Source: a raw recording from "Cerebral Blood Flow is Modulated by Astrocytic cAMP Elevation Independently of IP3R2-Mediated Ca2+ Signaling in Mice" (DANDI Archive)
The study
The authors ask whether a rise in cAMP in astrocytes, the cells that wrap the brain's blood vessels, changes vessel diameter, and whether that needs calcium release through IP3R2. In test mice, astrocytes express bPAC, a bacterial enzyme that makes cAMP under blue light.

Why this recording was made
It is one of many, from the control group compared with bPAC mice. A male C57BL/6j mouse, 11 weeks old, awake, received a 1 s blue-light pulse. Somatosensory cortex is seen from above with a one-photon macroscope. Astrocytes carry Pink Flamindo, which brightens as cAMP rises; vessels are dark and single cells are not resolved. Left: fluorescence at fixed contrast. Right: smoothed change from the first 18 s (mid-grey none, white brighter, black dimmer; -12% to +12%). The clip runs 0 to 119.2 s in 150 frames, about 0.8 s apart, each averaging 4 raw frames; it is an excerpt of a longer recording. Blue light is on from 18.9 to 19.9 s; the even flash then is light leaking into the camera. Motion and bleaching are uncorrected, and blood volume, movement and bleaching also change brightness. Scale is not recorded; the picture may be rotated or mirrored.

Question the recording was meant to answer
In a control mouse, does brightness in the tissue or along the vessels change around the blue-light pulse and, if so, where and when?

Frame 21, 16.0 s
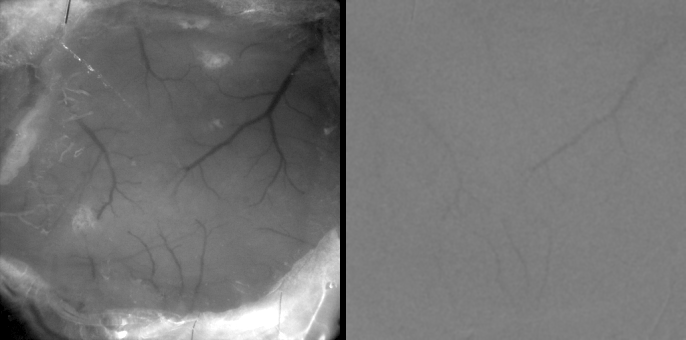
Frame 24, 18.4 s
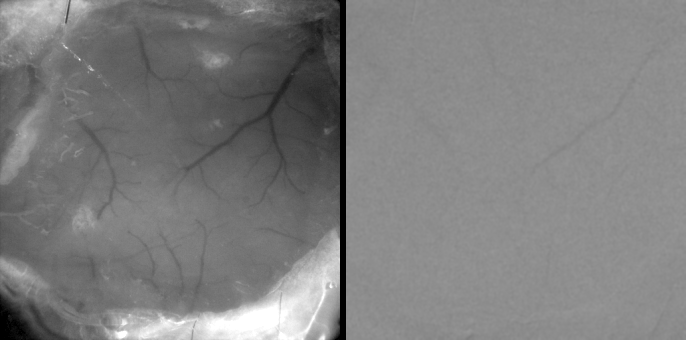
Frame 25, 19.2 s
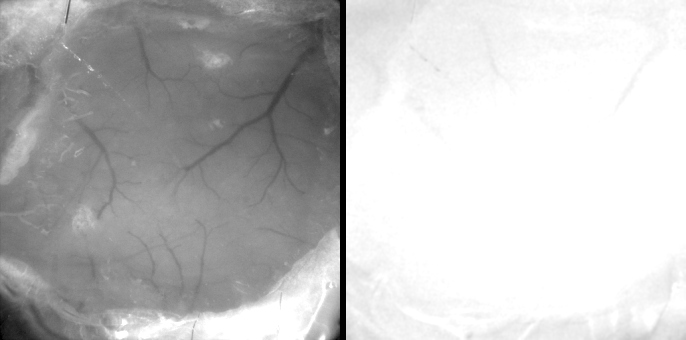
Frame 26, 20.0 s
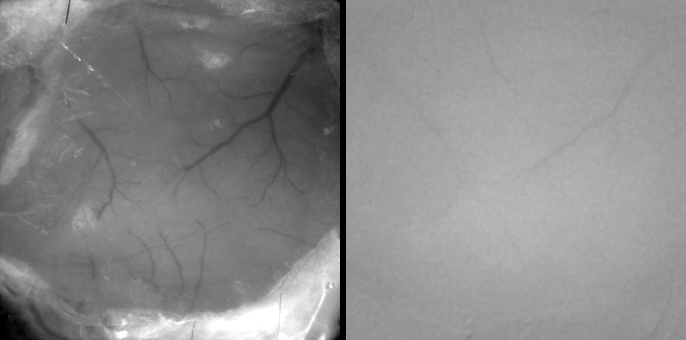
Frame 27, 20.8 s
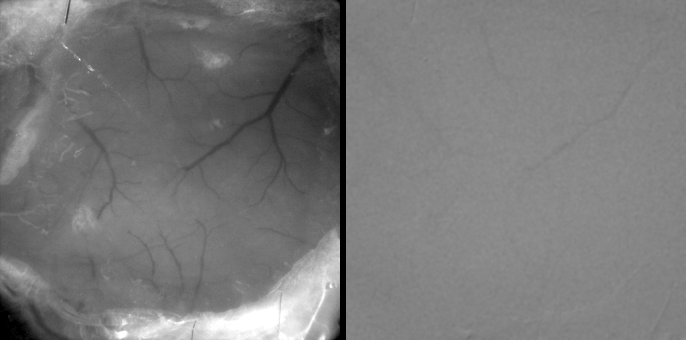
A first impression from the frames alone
Fillings may travel: lower branches fill and release first, trunk and upper tree hold longer. Seen: at 16.0 s the lower branches, lower left tree and trunk are darker while the upper tree has barely changed. By 16.8 s the upper tree has joined and the lower branches are losing their darkness. The order repeats after the light: lower branches are clearly dark at 36.0 s and largely back by 36.8 s, when the trunk and upper tree are dark and the tissue is dimmer. At 64.0 s the lower left tree is already bright while the trunk stays dark. Inference: the swings may not be purely simultaneous. Arterial branches could fill first, then capillaries, then draining veins, or the branches could differ in tone. The notes mostly stress synchrony, so this ordering could help tell arteries from veins.

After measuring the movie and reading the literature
Lower surface vessels often darken before upper ones
In one awake mouse, during slow spontaneous swings in vessel darkness, two lower branches usually darkened and recovered a few tenths of a second before the big upper vessel, in two recordings and before the blue light as well as after it; why is not known.

Two tests this claim needs could not be run: vessel identity from flow or oxygenation, and raw-rate traces (only 0.8 s frames are available). A third came out against a wider claim: vessel lag maps in two other control mice did not survive removal of tissue signal and motion. What follows concerns one mouse.

Its surface vessels show repeated slow darkening and lightening, mostly together. The first reader saw lower branches darken and recover first near 16 and 36 s. That is in the pixels: B1 is already back when the trunk is darkest. Counting every sizeable trunk fall, B1 and B2 lead in 6 of 7 here, and in 9 of 9 and 8 of 9 in a second recording of the mouse, though often by only 0.1-0.2 s. Over the recording B1 and B2 lead by 0.6 and 0.5 s, more than noise gives. The lower left tree is less consistent by event (5 of 7; 3 of 9), and the 64 s contrast is partly drift.

The size of the lead is uncertain. It shrinks to 0.1-0.2 s if less local background is removed, and hand-traced vessels keep it if tissue is regressed out. Mixing trunk and tissue signals explains part of it in the second recording but little here. In the slowest band it cannot be told from zero.

The order is better described as a difference in speed than as travel. A smoothed copy of each lower vessel matches the trunk better than a delayed one in 6 of 6 pairs, narrowly in the second recording. No delay is resolved along the trunk. The lead is largest in the larger falls and close to nil in several small ones.

The arteries, capillaries, veins sequence is not supported. The timed trees look like one class, probably veins, and paler crossing vessels look arterial without leading consistently; tissue dims after the trunk. Different drainage territories, arterial dilation and calibre remain open. The blue light is not needed, since falls near 4 and 16 s precede it.

Frame averaging and a single whole-frame registration treat all pixels alike and should not create an order, though they limit its precision. Ordered vascular lags are known: the nearest paper opened reports arterial lags of 0.95 s in anaesthetised rats, and others show retrograde dilation and draining-vein timing in awake mice. What is left as new is a small-scale order in one mouse. The source paper itself could not be read.

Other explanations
1. Artery, then capillary, then vein (first reader): 10%. Leaders and followers look like one class; the likely arteries D and X are at -0.2 and +0.3 s here, -0.3 and -0.2 in 268; tissue dims after the trunk, +0.7 and +0.5 s. Untestable without vessel identity.
2. Retrograde arterial dilation, if the dark trees are arteries: 20%. For: lower end of the left tree leads its upper part by 0.5 s in both recordings; modulation 12-20% of contrast. Against: morphology, no lag along the trunk.
3. Fixed delay between territories without smoothing: 20%. For: position dependence. Against: smoothing fits better.
4. Residual tissue signal left by background subtraction: 15% as main cause, likely as contributor to size. For: lead shrinks with partial background; in 268 a trunk-plus-tissue mixture takes B1 from -0.7 to -0.3 and lower left tree from -0.6 to -0.3 s; other mice's lag maps do not survive tissue regression, and here the early segments fail or lose their lead in that automatic test (11 of 14 kept, range -0.2 to +0.3 s). Against: here the mixture leaves B1 and B2 at -0.5 s, and hand-traced vessels keep -0.8 and -0.7 after regression; similarly weak vessels such as BR do not lead.
5. Image shift, readout or noise: under 3%.
6. Blue light: under 3%; falls near 4 and 16 s precede it.

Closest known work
Nearest: PMC12715225 (opened, passages): anaesthetised rat, vasomotion near 0.1 Hz with proximal middle cerebral artery leading distal by 0.95 s. Same: ordered sub-second lags in surface vessels. Differs: rat, anaesthesia, spectroscopy, identified arteries.
PMC7481125 (opened): awake mouse, evoked retrograde arterial dilation, 1.15 mm/s. Differs: stimulus, identified artery, measured diameter.
PMC11931294 (opened): awake mouse locomotion, vessel-specific timing including an early decrease in draining veins. Differs: triggered by locomotion, opposite early sign.
PMC11023696 (opened): awake mouse, vessels as fluorescence shadows, phases nearly synchronous across regions. Differs: stresses synchrony.
PMC6756514 and PMC7673396 (opened): human fMRI lag maps following vascular structure. Differs: coarse scale.
Left as new: only the small-scale order among neighbouring, probably venous, branches in one mouse.

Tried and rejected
Rejected: image shift and readout, noise bias, a wave along the trunk. Narrowed after this check: stable lag maps in other control mice did not survive tissue and motion regression; a fixed delay fits less well than smoothing; lower left tree lead is not consistent by event in 268. Lag tracked signal size (rho 0.70), but not after allowing for position (0.08). Change profiles match vessel profiles without edge peaks (output cut before X), which cannot separate widening from oxygenation. Main vessel map placed poorly on the anaesthetised movie (map correlation 0.46). First component analysis failed and was rerun.

